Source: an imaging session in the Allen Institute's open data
# A picture the cortex identifies and the mouse never reports

A trained mouse was earning water by licking whenever a flashed photograph changed. When the screen changed to one particular photograph, it never licked: 0 times in 25. When the screen changed away from that photograph, it licked 24 times in 25. Its visual cortex had no trouble with the picture, since the activity of the excitatory cells identified it on all 25 ignored occasions. Each picture set off a brief surge of total activity when it arrived, and the ignored picture's surge was the smallest of the eight.

The session thus separates two messages carried by the same neurons. Which cells fire says what is on the screen. How much they fire together says, roughly, that something is new. This mouse's choices looked more like the second message than the first. Two further events tested the circuit. The animal met skipped flashes for the first time, and after 41 minutes it abruptly stopped working.

## The circuit and the experiment

Primary visual cortex (V1) receives the eye's signals through the thalamus and passes them to higher areas, among them its neighbour, the lateromedial area (LM). Excitatory neurons in the upper layers carry much of this traffic. Their responses weaken when a stimulus repeats, which is called adaptation, and they depend on whether the animal is moving.

The mouse, a four-month-old male, made the calcium indicator GCaMP6f in its excitatory neurons. A two-photon microscope followed 562 cells about 11 times a second: 346 in V1, at depths of 150 and 225 µm, and 216 in LM, at 150, 225 and 300 µm. One of eight photographs, familiar from 21 earlier sessions, flashed for a quarter of a second every three quarters of a second, and repeated until it changed to another. Occasionally a flash was left out. Five minutes of grey screen came before and after the hour-long task, and a short film, shown repeatedly, ended the session.

For the first 41 minutes, the working period, the mouse ran at about 30 cm/s and reported 126 of 204 changes, typically within 0.4 s. It licked at only 4% of ordinary repeats. Afterwards it reported 4 of 100 changes. Unless another study is named, all numbers below come from this one session.

## The cells identify every change, but the mouse follows a ranking

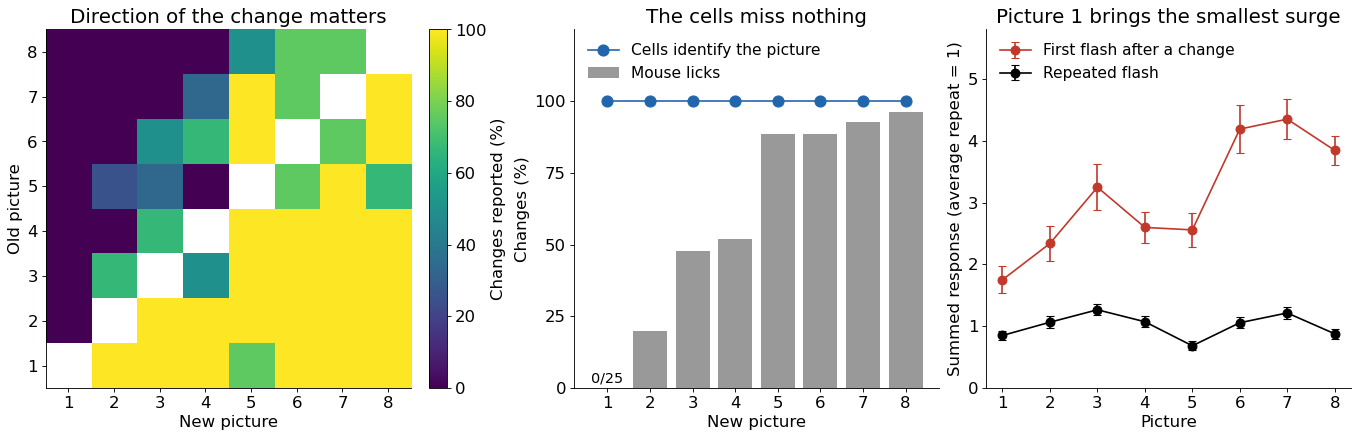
The pictures are numbered here by how often the mouse reported their arrival, from 0% for picture 1 (number 77 in the Allen collection) to 96% for picture 8. These rates were stable between the two halves of the working period (correlation 0.95).

The errors had a direction, as the left panel shows. The mouse reported 96 of 102 changes that went up the ranking and 30 of 102 that went down. Giving each picture a single score, and asking only how far the new score lay above the old, predicted 88% of choices that had not been used to set the scores. Always predicting a lick would have got 62%. Running speed and pupil size just before a change said little about the outcome.

The cells showed no such blind spot. A linear readout of their activity, tested on flashes it had not learned from, named the new picture on all 126 reported changes and all 78 missed ones (middle panel). A downstream circuit that compared each flash's identity with the last would have caught every miss, with false alarms on about 1% of repeats. The misses therefore did not come from closed eyes or from two pictures looking alike to these areas.

Lopsided errors are known in this task. Hu and colleagues (2021, PLoS Computational Biology) found that a model whose only memory was synapses that tire with use partly reproduced them, whereas a model that held the last picture in persistent activity did not. A plausible reading is that a picture is noticed when it recruits enough rested synapses. Going up the ranking would do that, and the reverse trip may not. Once they were repeating, however, high-ranking pictures evoked no more activity than low-ranking ones (right panel, black).

## A surge of activity goes with the report

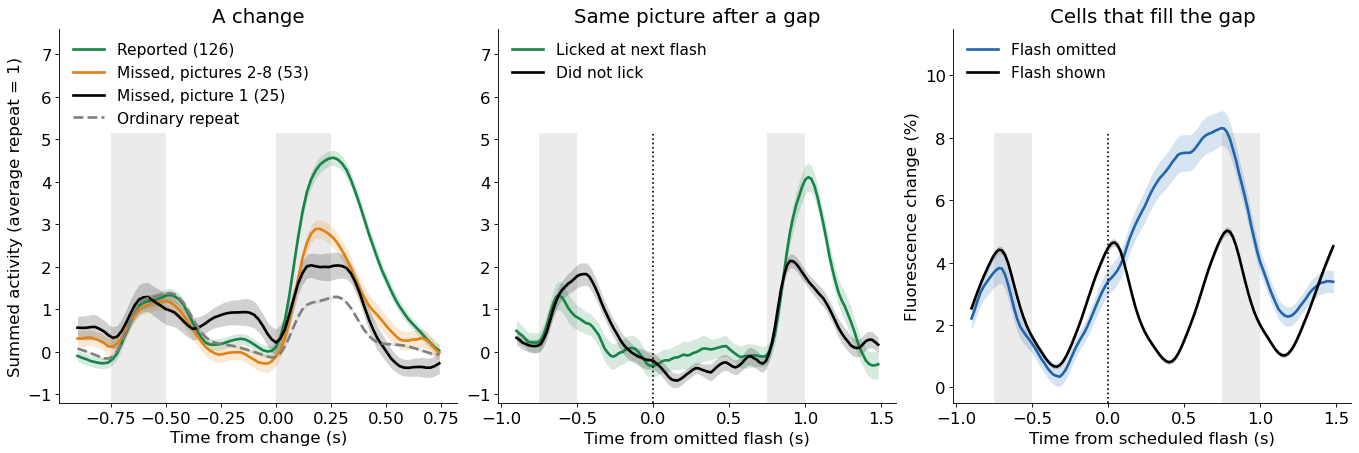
Grey bands in this figure mark the flashes. On the first flash of a new picture, the summed response of the population was three times its response to a well-worn repeat, 2.7 times in V1 and 3.7 times in LM. This total includes some glow from surrounding axons and dendrites, the neuropil, which surged in the same way. The surge lasted one flash. After missed changes, when drinking did not intrude, the second flash was already back at the repeat level.

Reported changes evoked 3.7 times the repeat response, and missed changes to pictures 2 to 8 evoked 2.3 times (left panel). Changes to picture 1 reached about 1.7 times. That value is the least certain, because activity happened to be high just before those changes, and the rise from that raised level was no bigger than a repeat's. Picture 1 was not a feeble stimulus in general. Its repeats evoked a roughly average response, and it excited 52 cells, against 30 to 65 for the others. Those cells responded about half as much again when it was new, but so did the cells for picture 7, which was reported 93% of the time.

Pictures with larger total surges tended to be reported more often (rank correlation about 0.8 over the eight; right panel of the first figure), a trend that was not reliable among the picture-driven cells alone. The old picture mattered too, as it did for the choice. Leaving picture 1 evoked about four times the repeat response, and leaving picture 8 about twice.

Movement is a serious rival explanation. Before licking, the mouse braked hard, and the brain began to slide by a few micrometres about 0.1 s after the picture appeared. Part of the extra signal on reported changes, and so part of both trends, may follow from the action. Movement cannot explain the whole surge, however. Changes still evoked 2.2 times the repeat response late in the session, when the mouse sat still and did not lick. The difference between reported changes and all missed ones also survived a stricter removal of the neuropil (3.3 against about 1.5 times), though it was then marginal when the same pair of pictures was compared.

Other results count against a simple threshold on these cells. A randomly chosen reported change had a larger surge than a randomly chosen miss only 75% of the time. Picture 3 produced a fairly large surge and was reported half the time, while picture 5 produced a modest one and was reported 88% of the time. During rest the surge no longer reliably followed the ranking, and picture 1's was not clearly smaller than the others (1.9 times, from only 12 changes). These small patches of cortex carry at most a partial reflection of whatever signal the mouse used.

## After a gap, the same picture could pass for a new one

If the mouse relies on recovery from adaptation, a longer pause should fool it even when the picture stays the same. A skipped flash stretches the grey gap from 0.5 to 1.25 s, and this animal had never met one before.

It ignored the gap itself, licking in 2 of 67 cases. When the same picture came back, the population responded at about 2.4 times the repeat level and the mouse licked in 28 of 86 cases, eight times its usual false-alarm rate. The response was larger when it licked, 3.2 against 1.9 times (middle panel above), although the two parted only once braking had begun and the difference was not reliable under the stricter neuropil correction.

The ranking appeared here too, with no change of picture at all. A returning picture from the top four drew a lick 45% of the time, and one from the bottom four 18% of the time. Licking after a gap was also described by Hu and colleagues, and it is what tiring synapses predict. The rebound looked different at rest, though. Total activity then crept up during the gap itself, and the returning picture added no more to it than an ordinary repeat did.

These mistaken licks fell from 55% in the first 12 minutes to 21% later. That looks like quick learning about gaps, but ordinary false alarms halved over the same period, from 6.5% to 3.0%. The mouse may simply have become less impulsive.

## A few cells climb in the gaps between pictures

Most cells were not excited by a skipped flash. Twenty-one, about 4%, became more active: 13 in LM and 8 in V1. Few of them were excited by any picture.

Their timing argues against an alarm raised by a broken prediction (right panel above). As a group they began to climb about a third of a second before the next flash was due, whether or not it came, and 14 of the 21 did so individually in ordinary gaps. A flash cut the climb short. Without one, it continued to roughly twice the usual height. The response was present among the first few omissions of the animal's life and did not grow or fade over the working period (correlation with time 0.02).

They were not merely returning to a resting level either, because 13 of them rose above their average during minutes of grey screen. One V1 cell brightened by 25% during omissions, responded to more than half of them, and averaged 2% or less during prolonged grey. Recent stimulation seems to prime these cells, and a slow rebound from inhibition is a reasonable guess at the mechanism.

Such ramps are typical of VIP inhibitory neurons and rare in excitatory cells in this task (Garrett and colleagues, 2020, eLife). Electrical recordings likewise show visual cortical firing that ramps straight through the moment of an omitted picture (Nitzan and Buzsáki, 2025, Science Advances). In this mouse the ramp needed no earlier experience of omissions.

## Rest changes the form of the response

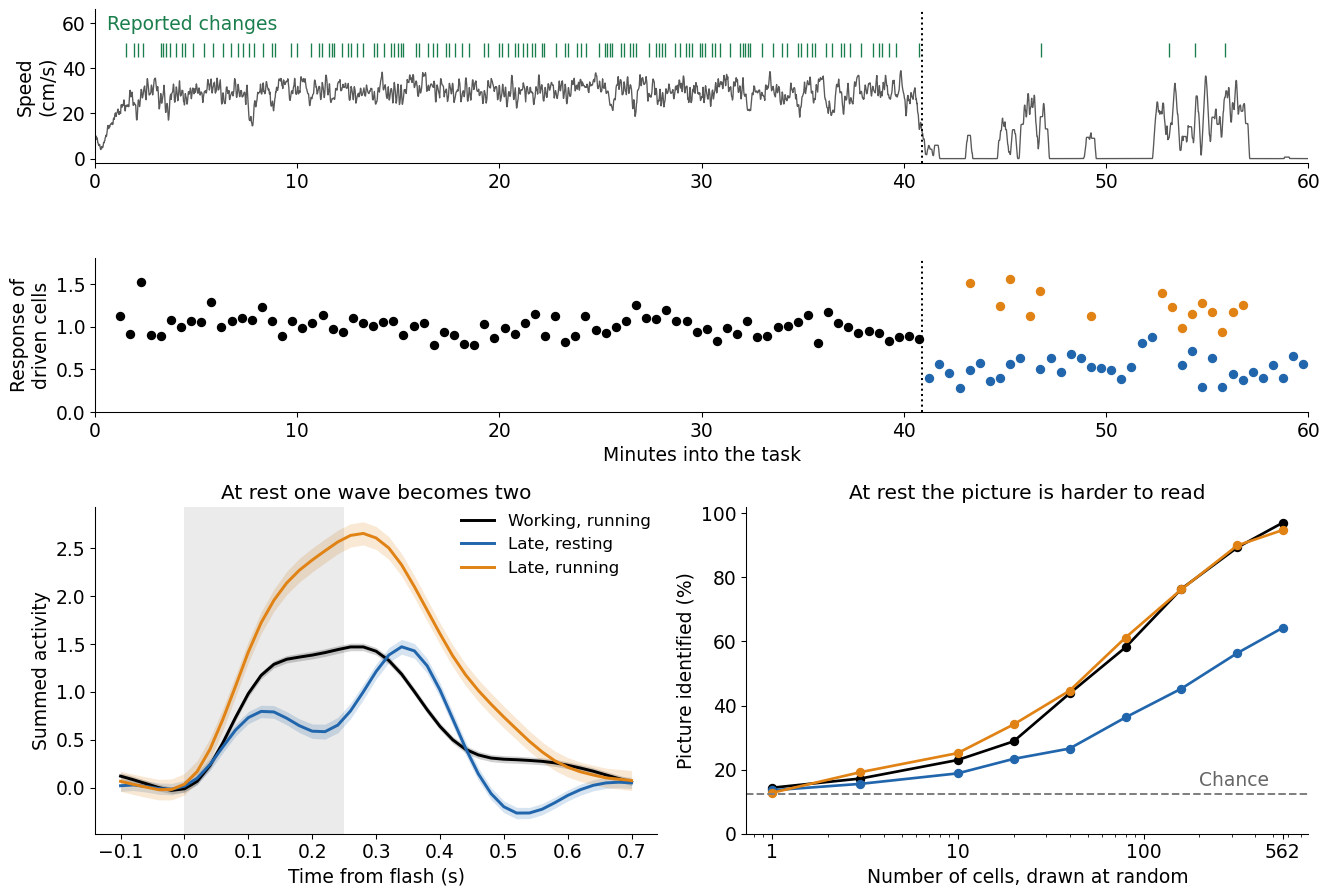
When the mouse quit, it also stopped running, and it sat still for three quarters of the remaining task. Within about a minute, the response of cells to the pictures that drove them fell to roughly half (52%, or between a third and two thirds depending on how the cells were picked). Cells driven during work weakened at every depth, but in the shallowest part of V1 other responses grew at rest and made up the loss.

The cortex did not simply go quiet, for the summed response stayed at 92% of its working level. Its shape changed. During running, each flash raised one sustained wave. At rest it raised two, one peaking 0.12 s after the picture appeared and a larger one at 0.34 s, just after it vanished. This activity said less about the picture. With equal amounts of data to learn from, a readout named the picture on 97% of repeated flashes during work and on 64% at rest. The pattern of preferences across cells also shifted. It correlated at 0.31 between work and rest, against 0.86 between separate samples of work and 0.60 between samples of rest.

Fading dye or drifting focus cannot explain this, because late bouts of running brought the responses back (orange in the figure). Driven cells then responded at 123% of their working level, and the readout learned during work was 95% correct. The summed response to mere repeats overshot to about twice its working level, so total activity reflects the animal's state as well as novelty. Yet the mouse reported only 4 of the 14 changes that fell in those bouts. A sharp picture code went with running more closely than with doing the task well.

Pupil size, the usual index of arousal, followed these states only broadly. The pupil was about 14% narrower at rest and, when it could be measured, about a fifth wider in the late runs, but within rest its size was unrelated to the response (correlation 0.02). The eye also shifted sideways at rest, by about a sixth of the pupil's width. That moves the picture across the cells' receptive fields and could account for some of the altered preferences. It is unlikely to account for most of the weakening, since responses were nearly as low (58%) on the 43 resting flashes when the eye was near its working position. They also fell to 61% during brief stops in the working period, mostly for drinking, when pupil and gaze had barely changed.

Horrocks and colleagues (2024, Nature Communications) showed with electrodes that locomotion turns transient V1 responses into sustained ones, and they point to the thalamus switching from burst to steady firing as a possible cause. A thalamus that bursts at each appearance and disappearance would fit the double wave seen here in both V1 and LM, but it was not recorded.

## Eight cells can do the work of three hundred

With the strict neuropil correction, 262 cells (47%) were excited by at least one picture, and 163 of those by exactly one. The standard correction gives 77%, so much apparent responsiveness may be borrowed from the surrounding tissue. Just 61 cells supplied half of all the excitation.

This unevenness sets how many cells a reader of the code needs. During work, 40 cells drawn at random named the picture on 44% of flashes, where chance is 12.5%. It took 160 to reach 76% and 320 to reach 89%. Eight well-chosen cells, the best one for each picture, also reached 89% on fresh flashes, though only about 40% once the mouse rested. At least six of the eight lay in LM. A downstream circuit with the right few inputs could therefore name the picture while the mouse worked. To notice a change that way, it would also have to remember the last one.

Many cells that the photographs did not excite were still visual. The film, during which the mouse sat still, reliably drove 58% of all cells, and it did so about equally among those the pictures excited (59%) and those they did not (57%). Some others were suppressed by pictures. That left 82 cells, 15%, with no detectable response to pictures, omissions or film (7% under the standard correction). They made up 22% of cells at 150 µm, 11% at 225 µm, and one of the 62 at 300 µm, although the shallow V1 field had also drifted most by the time of the film. Eighty of the 82 produced clear calcium transients at other moments, as expected when cells are found by their activity. They may be tuned to things that were never shown.

## One cell prefers a blank screen

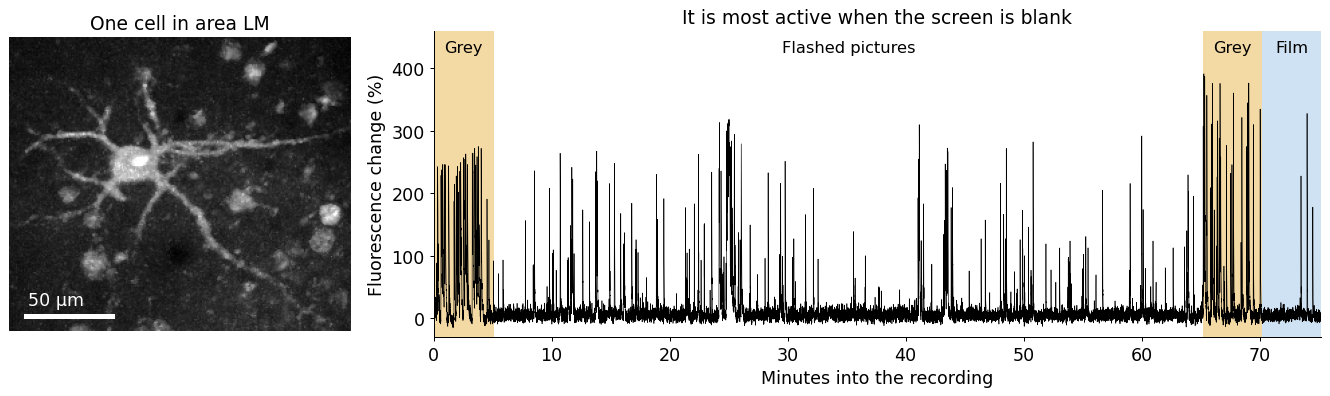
The brightest cell at 150 µm in LM stood out from all its neighbours. Its dendrites lit up in a star reaching more than 100 µm from the cell body. It was strongly active, meaning more than 50% above its resting brightness, for 42% of the first grey period and 23% of the second. That fell to 6% during the flashed pictures and 2% during the film. The mouse ran through most of the first grey period and sat through most of the second, so the preference belongs to the screen and not to running.

It was one of the 21 cells that climbed during omissions, but unlike most of them it was far more active in prolonged grey. It behaves like a neuron held down by visual contrast. Its identity is uncertain. The shape would suit a shallow pyramidal cell seen from above or a stray labelled interneuron. Its unusual brightness, signals that took seconds to fade, and one plateau lasting 26 s could also mean that it was overloaded with indicator.

## What the session suggests

While this mouse worked, V1 and LM supplied a nearly flawless account of which picture was present, and the animal still missed 38% of the changes. Its misses and its false alarms after gaps both broadly fit a cheaper strategy, which is to lick when visual activity jumps far enough. Adaptation would provide that signal without any stored image, at the price of overlooking some pictures and overreacting to pauses. That remains an interpretation of correlations in one animal. It predicts that briefly boosting these cells as picture 1 arrives would make the mouse report a change that its cortex had been identifying all along.

